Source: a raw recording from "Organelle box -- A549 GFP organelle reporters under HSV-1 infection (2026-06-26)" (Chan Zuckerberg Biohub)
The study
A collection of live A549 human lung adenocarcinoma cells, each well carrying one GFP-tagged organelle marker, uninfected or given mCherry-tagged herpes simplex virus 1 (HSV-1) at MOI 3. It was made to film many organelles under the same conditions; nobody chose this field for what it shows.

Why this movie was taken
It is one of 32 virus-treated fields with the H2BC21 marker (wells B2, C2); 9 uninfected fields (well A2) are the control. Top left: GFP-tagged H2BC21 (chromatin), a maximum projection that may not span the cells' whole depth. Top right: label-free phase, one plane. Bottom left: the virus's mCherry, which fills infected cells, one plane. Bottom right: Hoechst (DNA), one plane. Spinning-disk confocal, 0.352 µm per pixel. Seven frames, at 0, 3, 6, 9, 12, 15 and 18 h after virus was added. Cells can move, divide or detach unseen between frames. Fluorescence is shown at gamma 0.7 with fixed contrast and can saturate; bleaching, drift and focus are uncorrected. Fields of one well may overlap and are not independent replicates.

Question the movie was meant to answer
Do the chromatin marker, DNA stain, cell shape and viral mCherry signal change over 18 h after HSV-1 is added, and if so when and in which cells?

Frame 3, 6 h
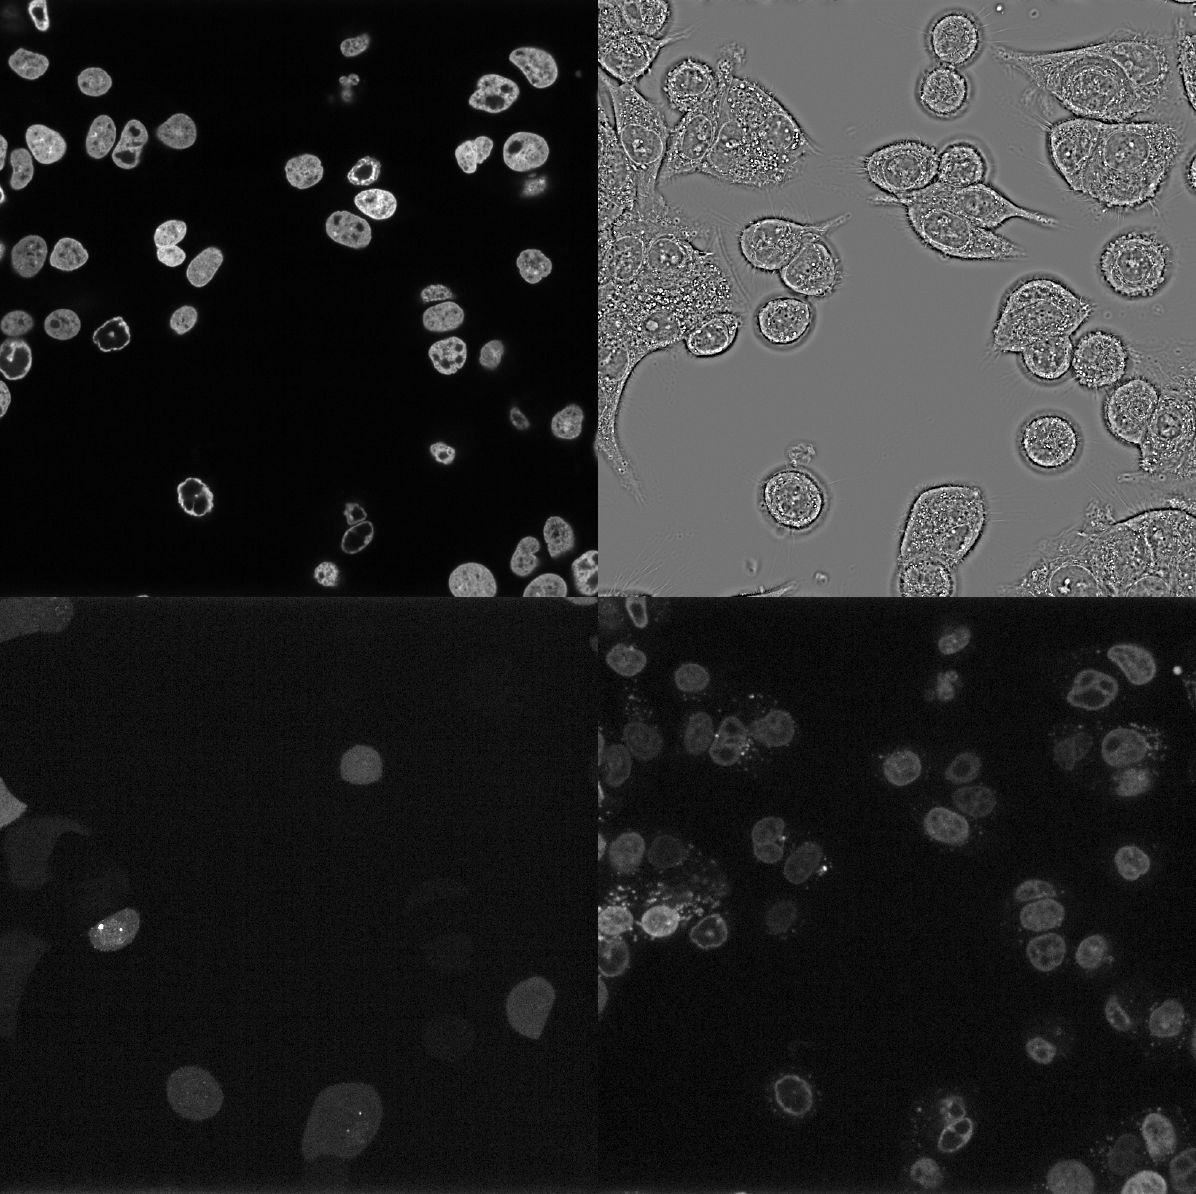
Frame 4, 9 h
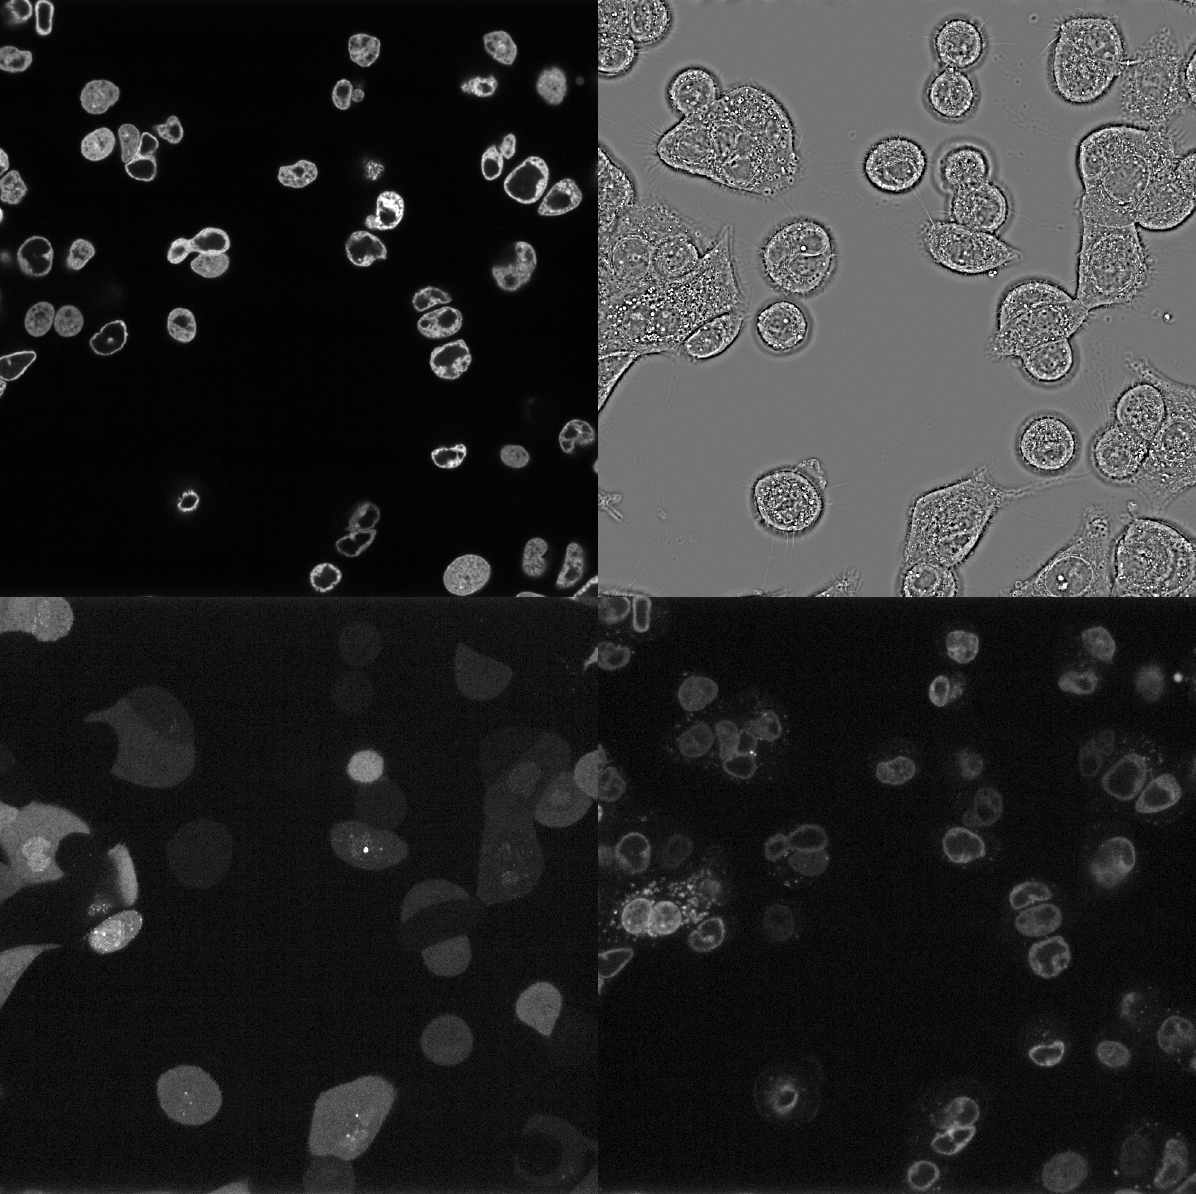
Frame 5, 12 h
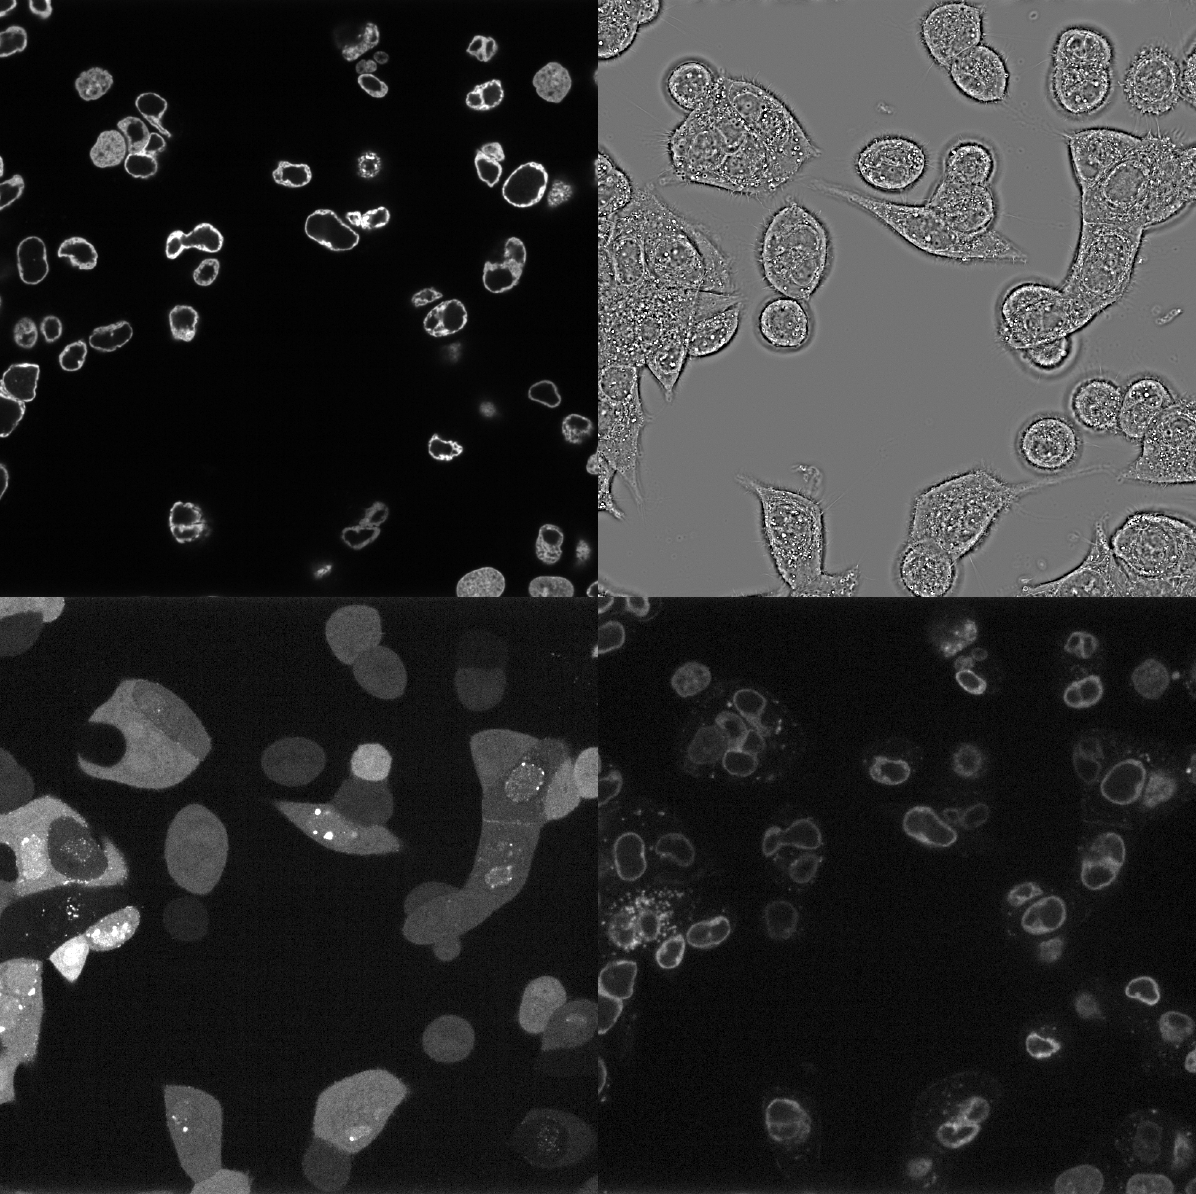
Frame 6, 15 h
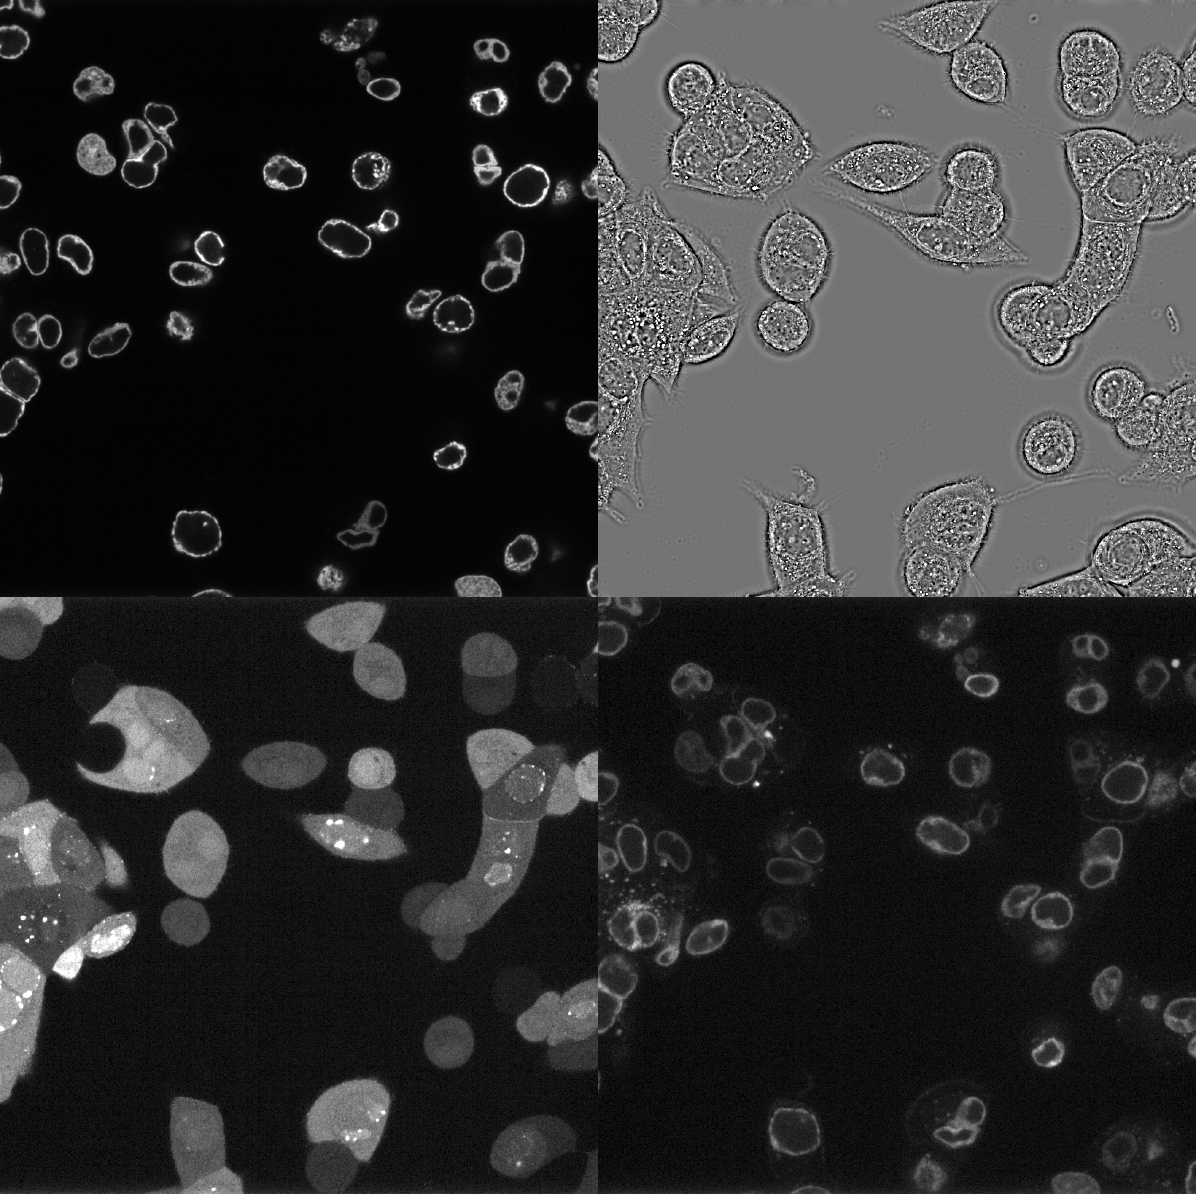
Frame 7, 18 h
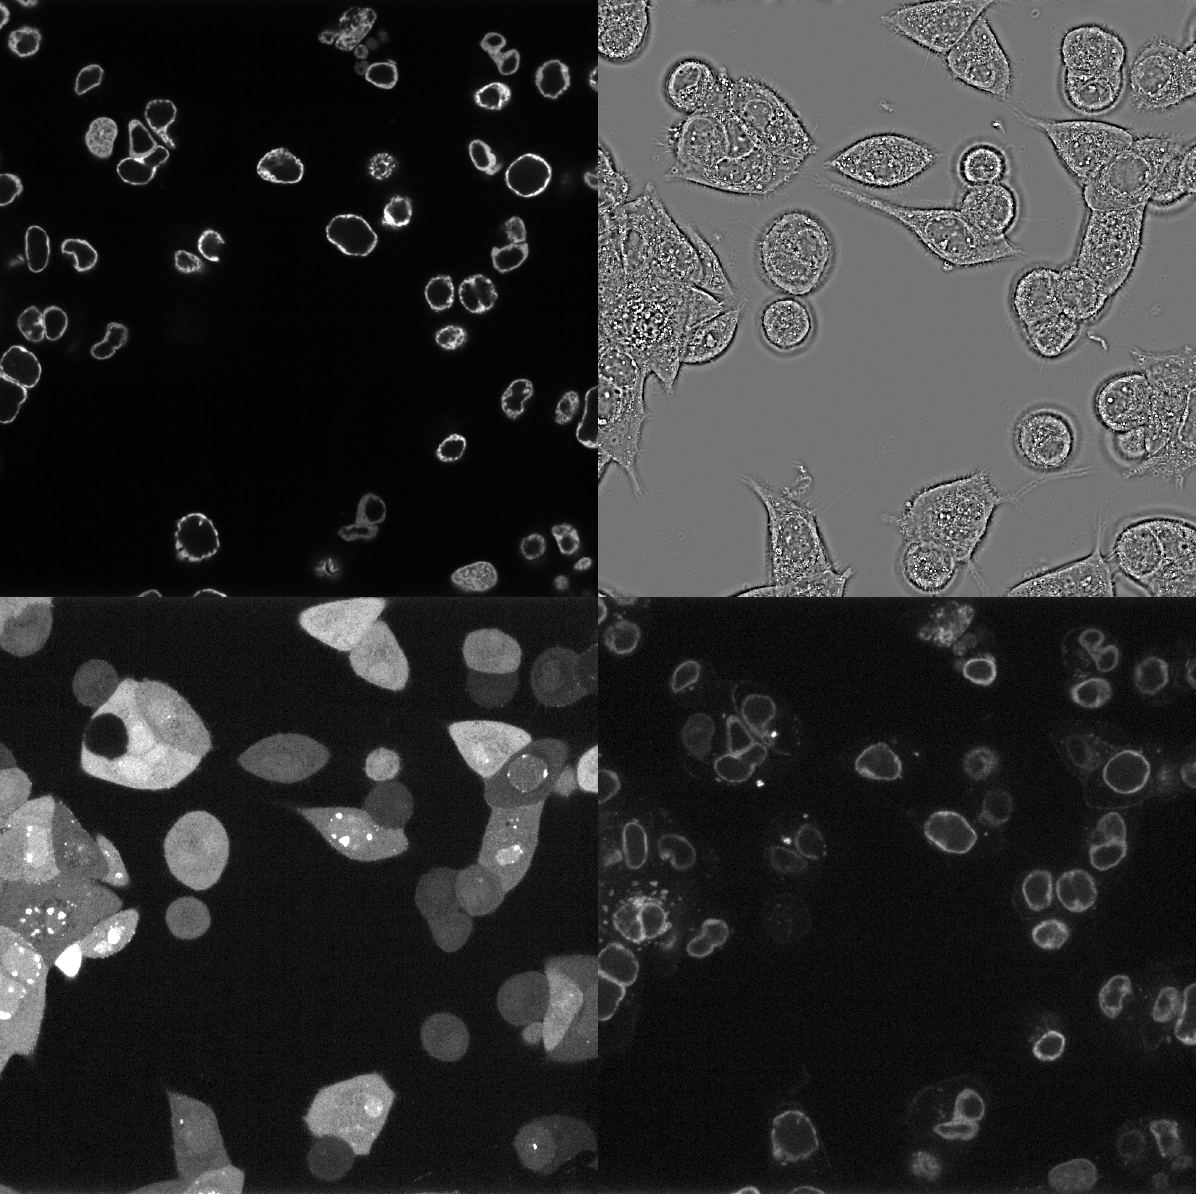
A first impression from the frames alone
MCherry puncta appear before diffuse reporter in the Hoechst-speckled cell. Seen: at 9 and 12 h this region holds small bright mCherry specks while the surrounding cytoplasm is almost dark. Diffuse reporter becomes clear at 15 h, and the puncta are larger and gathered near the paired nuclei by 18 h. Hoechst showed extranuclear specks in the same cell from the start. Aggregation of the cell's own abundant reporter should follow diffuse signal, so this order is unexpected. Inference: the specks could be mCherry taken up from infected neighbours into endolysosomes (mCherry resists acid), reporter incorporated in virus particles or light particles, or autofluorescent vesicles that also hold dye. The cell's late infection makes uptake of neighbour material worth considering.

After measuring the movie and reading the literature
Red viral dots cluster in one dim cell
In one herpes-exposed cell a cluster of bright viral red dots appears outside the nuclei while the rest of the cell is only faintly red, but an out-of-focus infected neighbour touches the same spot, so where the dots came from cannot be decided.

What would decide this, a z-stack in mCherry, the reporter's identity, a lysosome marker and a block on new protein synthesis, cannot be run here. The claim kept is small: in one cell, in one of four infected movies, a cluster of viral red dots lies outside the in-focus nuclei at 9 and 12 h.

The speckled cell has two nuclei. No dots are detectable through 6 h; eight appear at 9 h, well above noise, all outside its nuclei. At 12 h a cluster, now brighter, still sits beside the right nucleus after both moved left. A strict search found no other compact cluster in a dim cell and nothing in two uninfected movies.

The first reader's order is weaker than stated. Diffuse reporter is plain at 12 h (33.6 against 16.1), and a faint excess exists at 9 h. Precedence is therefore not shown. The large 15-18 h foci are mostly inside the nuclei, so the early cluster did not simply grow. The dots do not match the Hoechst specks, and uninfected speckled cells have none: autofluorescent vesicles are unlikely.

I first thought foci in almost dark cells were routine. Counting says otherwise: 2 of 232 nucleus-frames with near-dark cytoplasm, both intranuclear. The reporter can form foci, but this cell is unusual.

Three sources remain. At 9 h an out-of-focus nucleus and a haze of mCherry, rising toward a bright neighbour, adjoin the cluster. Overlap is the leading reading, although the haze is gone by 12 h and a cluster is not. Second, the cell's own early reporter may gather beside its nucleus, as published for vhs-GFP and gC-mCherry. Against it, both nuclei look normal at 9 h, while 44 of 50 nucleus-frames with foci and dark or dim cytoplasm had hollowed chromatin, a class including some misread bright cells. Third, the cell may have taken up virus material from neighbours. A row of specks round a non-glowing cell with an intact nucleus in another well looks like bound particles, and red capsids inside or at the rim of infected cells are published. But those specks stay at the rim and are mostly dimmer.

Seen: position, timing, counts. Inferred: that the reporter is virion-associated. Untested: source and compartment. Single mCherry and Hoechst planes could create the apparent location, though not the dots themselves; fixed contrast may hide faint diffuse signal.

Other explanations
1. Uptake of neighbour-derived virus material, about 22%. FOR: extranuclear, before visible chromatin change; in B2_8 specks ring the rim of a cell with an intact nucleus and no visible diffuse mCherry, as bound particles would. AGAINST: those specks are peripheral, not gathered, and dimmer (median DoG 10-12, maximum 14-25 over three boxes, against 13-37 at 9 h and up to 99 at 12 h; ranges overlap at 9 h); no match to Hoechst vesicles. A z-stack, lysosome marker and translation block cannot be run here.
2. Autofluorescent or dye-loaded vesicles, under 2%. AGAINST: 0 spots in this cell at 0-6 h, 0 in uninfected movies with speckled cells, no Hoechst correlation.
3. Hoechst bleed-through, under 1%: bright Hoechst specks at 0-6 h give no mCherry.
4. Noise, saturation, gamma or reduction creating the dots, under 1%: spots are 9-26 noise SD at 9 h and unsaturated. Fixed contrast and gamma may hide very faint diffuse signal. GFP is a projection but mCherry and Hoechst are single planes, so height, overlap and 'outside the nucleus' are uncertain for out-of-focus nuclei: this could produce the apparent place, not the dots.

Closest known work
Nearest: PMC9327678 (passages opened). vhs-GFP HSV-1 is first detectable as juxtanuclear clusters at 8-10 h, then throughout the cytoplasm. Same: cluster first, general signal later. Differs: other protein and cell type, fixed cells. Left as new: at most one live cell with an unknown construct and unresolved overlap.
PMC7948757 (passages opened): gC-mCherry first juxtanuclear, then spreads; a known glycoprotein fusion.
PMC9241892 (passages opened): mRFP-VP26 HSV-1/PRV capsids as puncta inside and at the rim of cells, including already infected ones. Same: virus-borne red puncta not needing own expression. Differs: applied inoculum, 3D counting.
PMC3432071 (passages opened): tagged VP26 nuclear aggregates, like the later foci; differs in strain and tag.
PMC5977239 (passages opened): VP26-mNeonGreen HSV-2 with nuclear, cytoplasmic and membrane fluorescence; no time order.

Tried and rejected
Autofluorescence and bleed-through: rejected. Identity with Hoechst specks: no correlation. Glare as sole cause of the weak 9 h excess: empty ground at matching distances is nearly flat, though an out-of-focus cell could contribute. 'Ordinary early pattern in near-dark cells': dropped on the count, 2 of 232. The broad extranuclear detectors of checks mostly picked up edges and texture of bright cells and are not used for counts; the strict one recovers the known cluster. Nucleus-frames repeat the same cells over time and are not independent. Integrated cluster brightness (22,024 at 9 h, 39,253 at 12 h) includes haze and saturation and is not relied on.

